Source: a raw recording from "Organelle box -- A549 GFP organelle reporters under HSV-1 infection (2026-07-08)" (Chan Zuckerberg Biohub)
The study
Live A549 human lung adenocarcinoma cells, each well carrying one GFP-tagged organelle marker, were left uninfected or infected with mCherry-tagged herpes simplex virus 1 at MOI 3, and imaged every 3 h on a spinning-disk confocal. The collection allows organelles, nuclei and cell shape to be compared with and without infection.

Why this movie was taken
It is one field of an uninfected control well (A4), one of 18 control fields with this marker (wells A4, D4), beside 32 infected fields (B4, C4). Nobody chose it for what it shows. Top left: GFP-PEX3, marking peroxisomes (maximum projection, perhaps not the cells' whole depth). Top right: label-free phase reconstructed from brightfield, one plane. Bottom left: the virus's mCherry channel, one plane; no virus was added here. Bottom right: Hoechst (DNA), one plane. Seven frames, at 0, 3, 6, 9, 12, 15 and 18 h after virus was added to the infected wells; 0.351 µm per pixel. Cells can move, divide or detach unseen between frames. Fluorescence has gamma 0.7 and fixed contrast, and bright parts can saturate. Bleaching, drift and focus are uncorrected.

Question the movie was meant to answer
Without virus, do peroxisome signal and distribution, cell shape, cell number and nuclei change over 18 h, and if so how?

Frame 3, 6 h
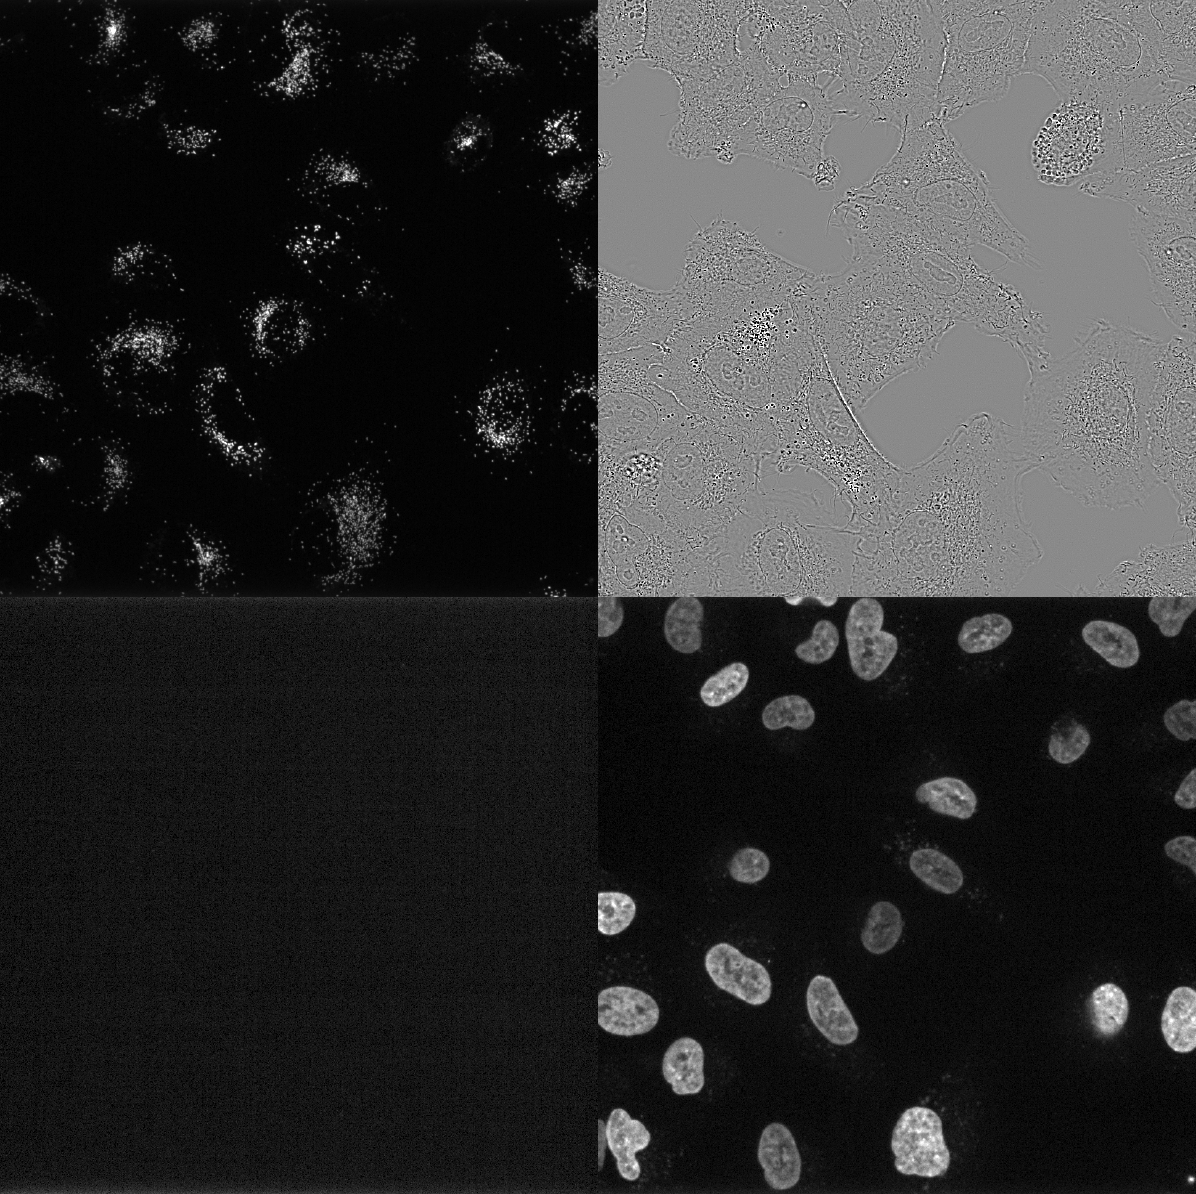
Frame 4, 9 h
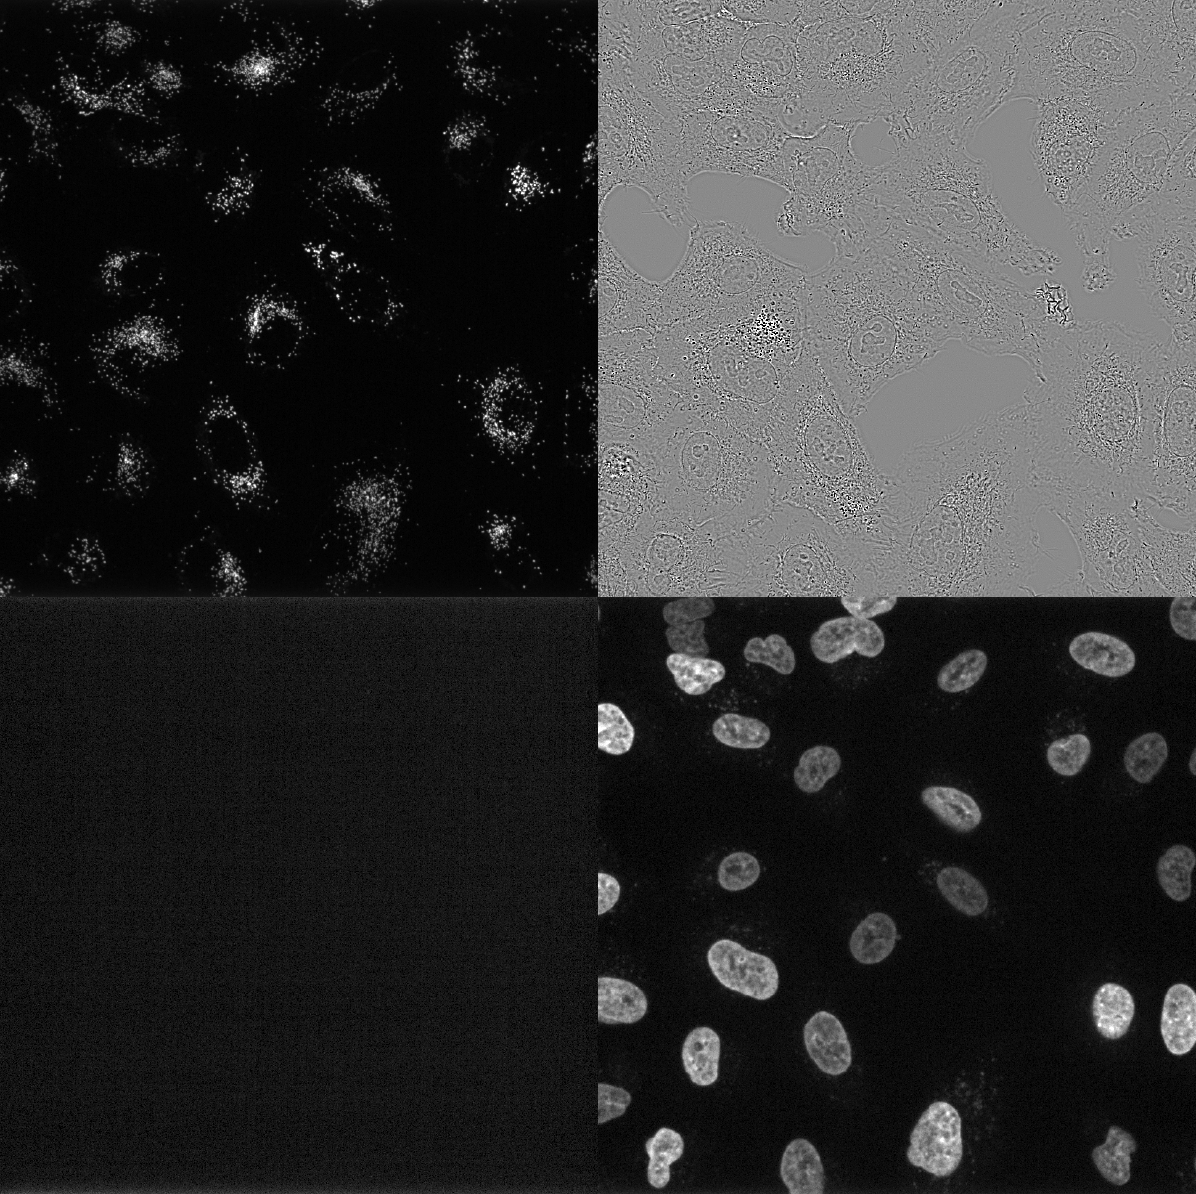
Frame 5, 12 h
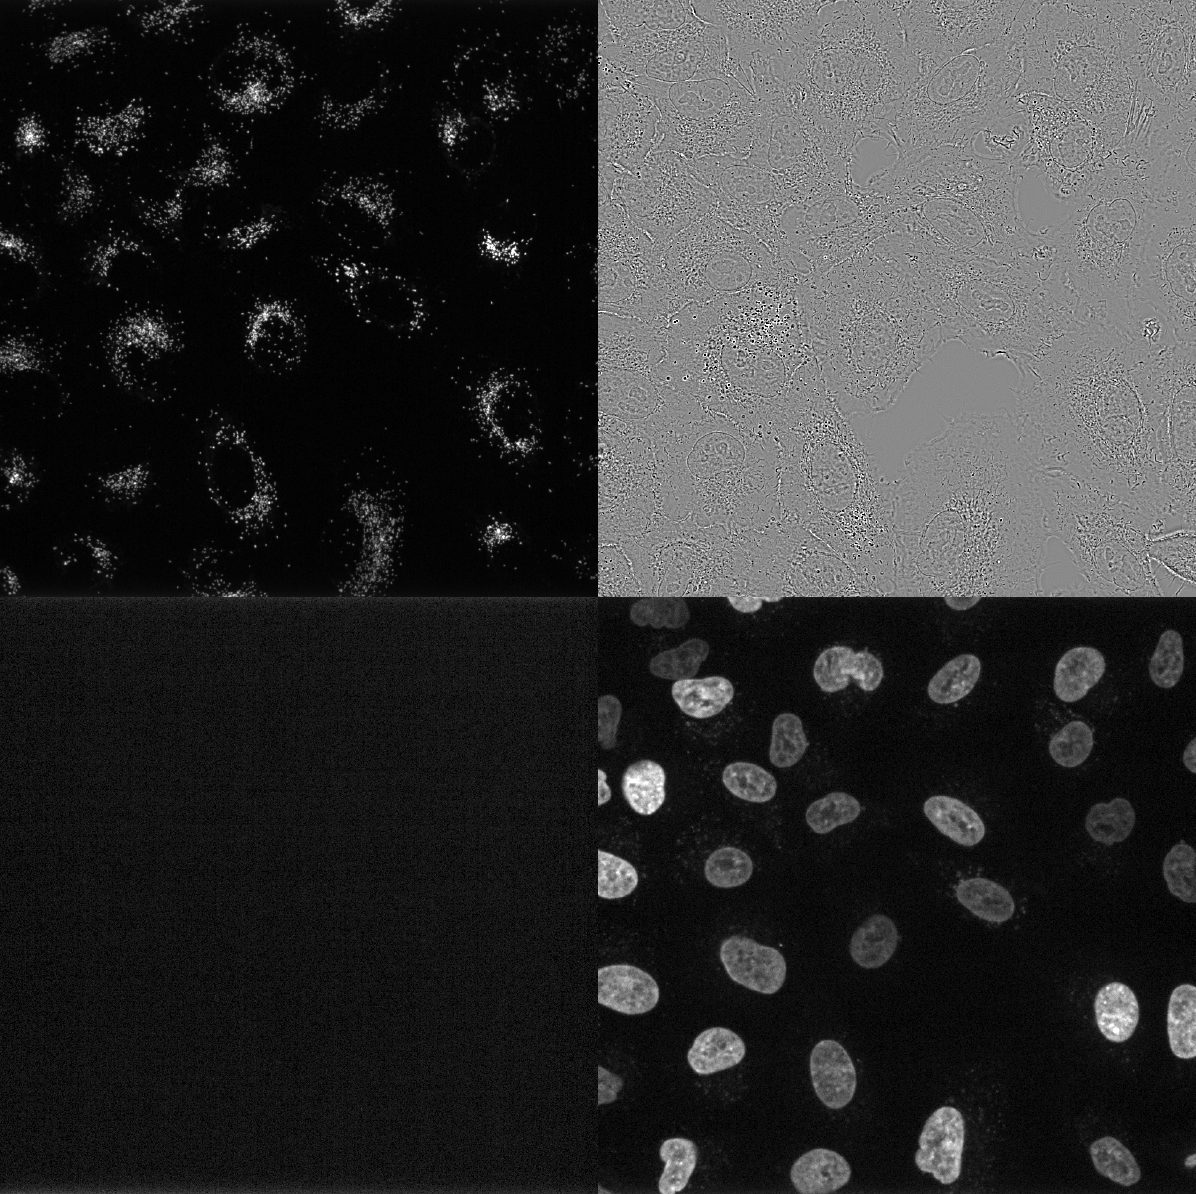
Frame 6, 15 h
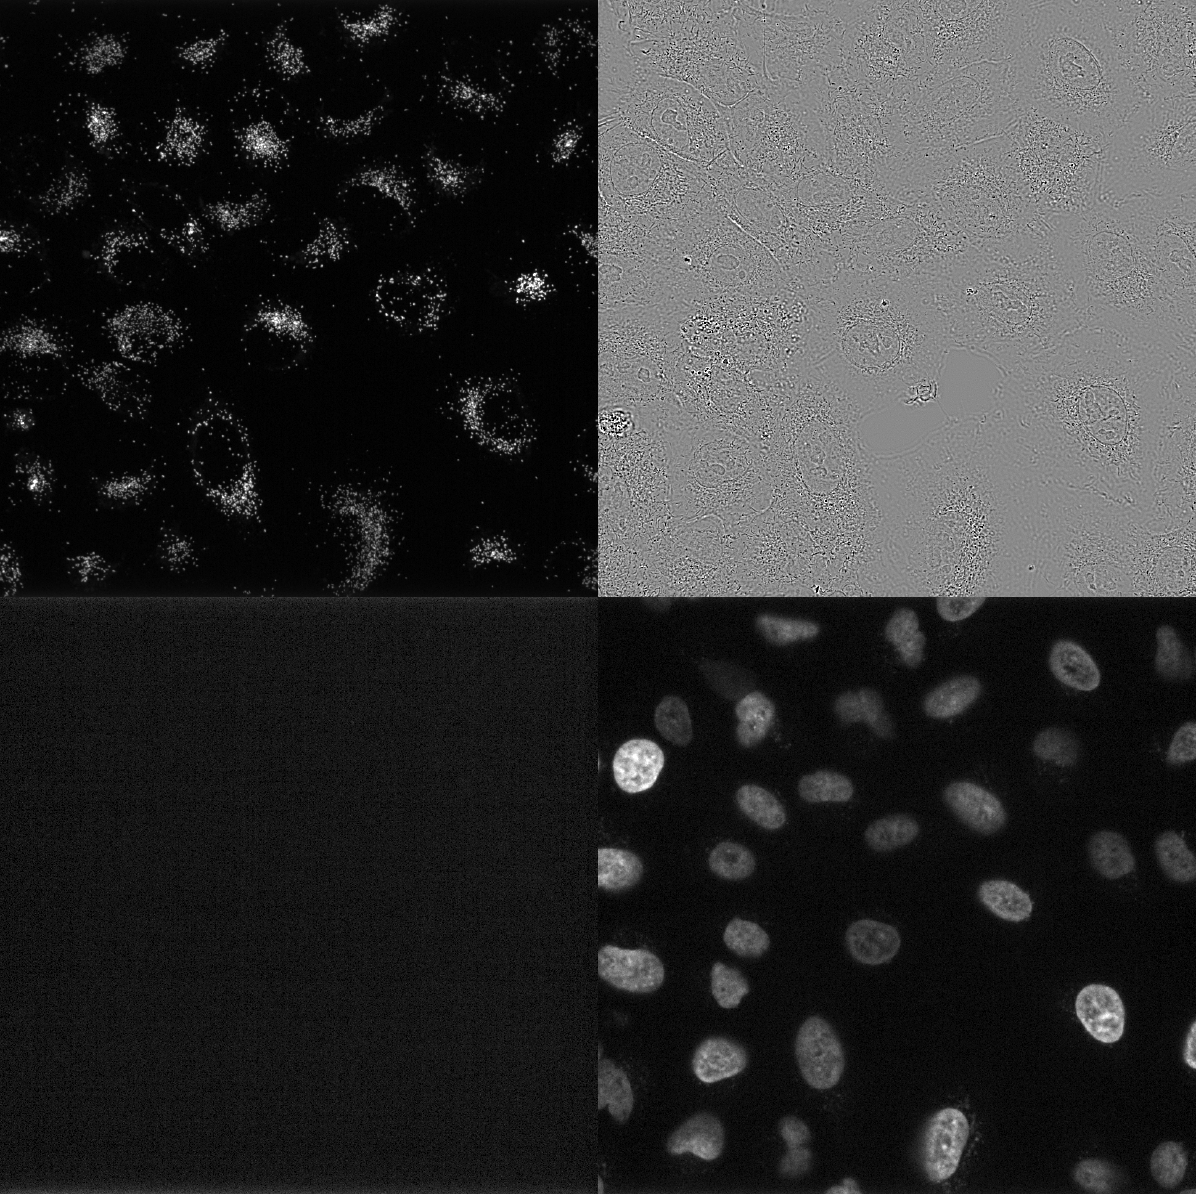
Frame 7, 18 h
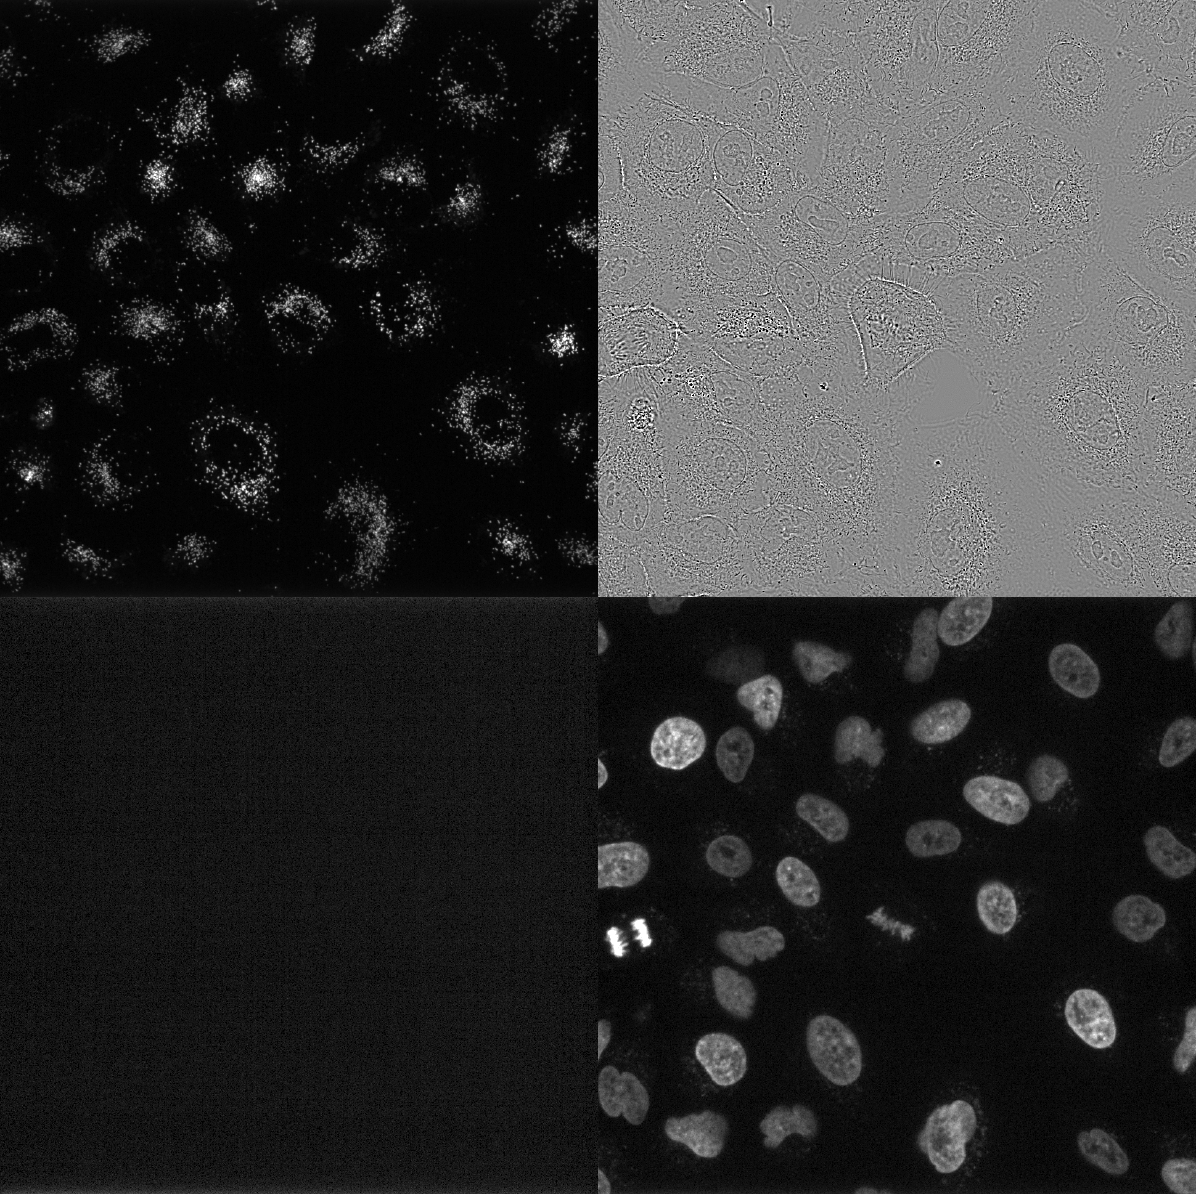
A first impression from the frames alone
One-sided interphase peroxisome cap carries into metaphase and may bias inheritance. Seen: at 15 h the peroxisomes form a tight cap on one side of the nucleus. At 18 h the same cell has a metaphase plate, with about nine-tenths of the signal still on the cap's side (my measurement in the notes). Established: peroxisomes in other cells can gather at both spindle poles, which would favour even sharing. Inference: the layout before mitosis may set each daughter's share, so an ordinary interphase asymmetry becomes a lineage difference in organelle content. The movie ends before the split, and the plate could be tilted.

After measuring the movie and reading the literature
Peroxisomes still one-sided at metaphase in one cell
In one uninfected human lung cancer cell, about nine-tenths of the peroxisome signal was on one side of the lined-up chromosomes, the same side as 3 h earlier; whether its daughters shared it unequally was not filmed, and in three other cells followed on, the richer side predicted the richer daughter in only two.

The test that the inheritance idea needs most cannot be run: the movie ends before the index cell divides. The nearest substitute is inconclusive. Of three other metaphase cells with candidate daughters, the richer side became the richer daughter in two; in the third it reversed.

What is seen is one clear cell. At 18 h, 87-92% of its linearised PEX3 signal lies on one side of a sharp, edge-on metaphase plate, as an arc round one half-spindle. Three hours earlier 98% lay on that side. By number of resolved spots the split is only 72%; 59% of the cell's area is on that side. The GFP panel is a maximum projection that may miss depth, and total signal fell by a fifth; if all the loss were on the poor side, the share would be about 73%.

One-sided peroxisomes are ordinary in interphase here (146 nuclei, median 0.94, a measure biased upward). In three other control movies, nine early mitotic cells had 66-92% on the richer side; the three other metaphase plates had 0.79, 0.80 and 0.66. Counting the index cell, 7 of 9 cells with a candidate predecessor kept the direction within 35°; two turned 70° and 80°. That beats shuffled partners (p = 6e-5, or 0.002 in a stricter set) but is no better than clearly ordinary interphase persistence (143 steps, median 30°, 60% within 35°). So mitotic entry does not obviously erase the side, and nothing suggests a special memory.

Among eight sister pairs, the richer sister held 0.70, 0.52, 0.76, 0.72 and 0.62 in controls and 0.83, 0.85 and 0.78 in infected wells at 0 h. Six of eight are at least 0.70, but in all five of those with outlined areas the richer sister was larger. Pairs were outlined by hand, unblinded, and only two of them (0.72 and 0.62) came from cells seen at metaphase. Rounded cells lose about half their apparent signal, so depth or overlap could distort these shares.

I infer that the interphase cluster is incompletely dispersed at mitotic entry. The cause, any centrosome link and any lineage effect are untested. The nearest paper opened, PMC12033372, already reports unequal peroxisome content in some normal mouse mammary divisions; PMC13337110 reports it after RTN4 loss in HeLa, and PMC2633614 expects clustering at both poles. What remains new is a one-sided metaphase layout in unperturbed A549 on the side held before mitosis. Dense 3D imaging with a centrosome marker through cytokinesis would decide; the archive's 3D GFP stacks could remove the depth doubt first.

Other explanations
1. Projection or depth artefact. The GFP panel is a maximum projection that may miss depth, so it could exaggerate or hide asymmetry; overlap in the dense arc would instead understate it. For: GFP loss of 20% (index) and about 50% (rounded cells). Against: flat index cell, sharp edge-on plate, worst case about 73% (a check and arithmetic). As the whole cause in the index cell: about 12%. It could account for more of the sister and rounded-cell numbers. 
2. Off-centre plate or unequal daughter size. For: 59% of area on the cap side; richer sister larger in 5 of 5 outlined unequal pairs. Against: 7.6-fold density difference in the index cell; signal share exceeds area share in those pairs (0.70 vs 0.56; 0.76 vs 0.60; 0.83 vs 0.65; 0.85 vs 0.57; 0.78 vs 0.64). Index cell, main cause: about 10%. Sister inequality, a large part: about 50%. 
3. Rebalancing after metaphase. For: followed cells go from 0.79, 0.80 and 0.66 to richer-daughter shares of 0.55 (side reversed), 0.68 and 0.57. Against: 6 of 8 pairs are at least 0.70, mostly a different set of cells. About 50%. 
4. Clustering at both spindle poles. Against: arc round one half-spindle, little on the other. Index cell: about 5%. 
5. GFP-PEX3 expression altering positions: not testable here.

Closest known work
NEAREST: PMC12033372 (2025, passages opened). Same: total peroxisomal content is unequally apportioned in a subset of mouse mammary luminal and basal divisions (text citing its Supplementary Fig. 2d, not viewed). Different: mouse primary cells, peroxisome age; the passages read do not link the split to the interphase layout. 
PMC13337110 (2026, passages opened). Same: asymmetric metaphase organelles (ER) and unequal daughters, peroxisomes (PEX14) included. Different: caused by RTN4 loss in HeLa; wild-type daughters receive similar ER. 
PMC2633614 (2009, passages opened): peroxisomes at both spindle poles in HEK293 and HeLa, said to ensure equal numbers; NIH3T3 only from late anaphase. Opposite expectation, with cell-line differences. 
PMC6664238 (review, passages opened) reports Asare et al. 2017 (PMC5333555, not available): spindle-pole peroxisomes in skin. 
PMC12706016, PMC12660846 (search results only): unequal mitochondria in asymmetric divisions. 
LEFT AS NEW: one-sided peroxisomes in unperturbed A549 at metaphase, on the side held 3 h before. The step to inheritance is not shown.

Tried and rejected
Saturation, gamma, radius, background and threshold as causes: share stays 0.87-0.92. Small plate position or angle errors, including misregistration of a few pixels: at least 0.80 to 3.5 µm or 20°. Area alone: 59% against 92%. Stable cap through the movie: rejected, rotated about 65°. Special mitotic memory: rejected, interphase persistence is similar. Frame-7 anaphase cell: cut by the frame edge, not scored. Main frame 2 DNA figure and D_4_1 top-edge pair: looked at, not used. Large-circle post-division splits: replaced. Daughters of cells 3, 4, 9, 12, 14 and 15 one frame on: identity or plate axis too uncertain to score. Sister pairs were outlined by hand after they had been seen, so not blind.

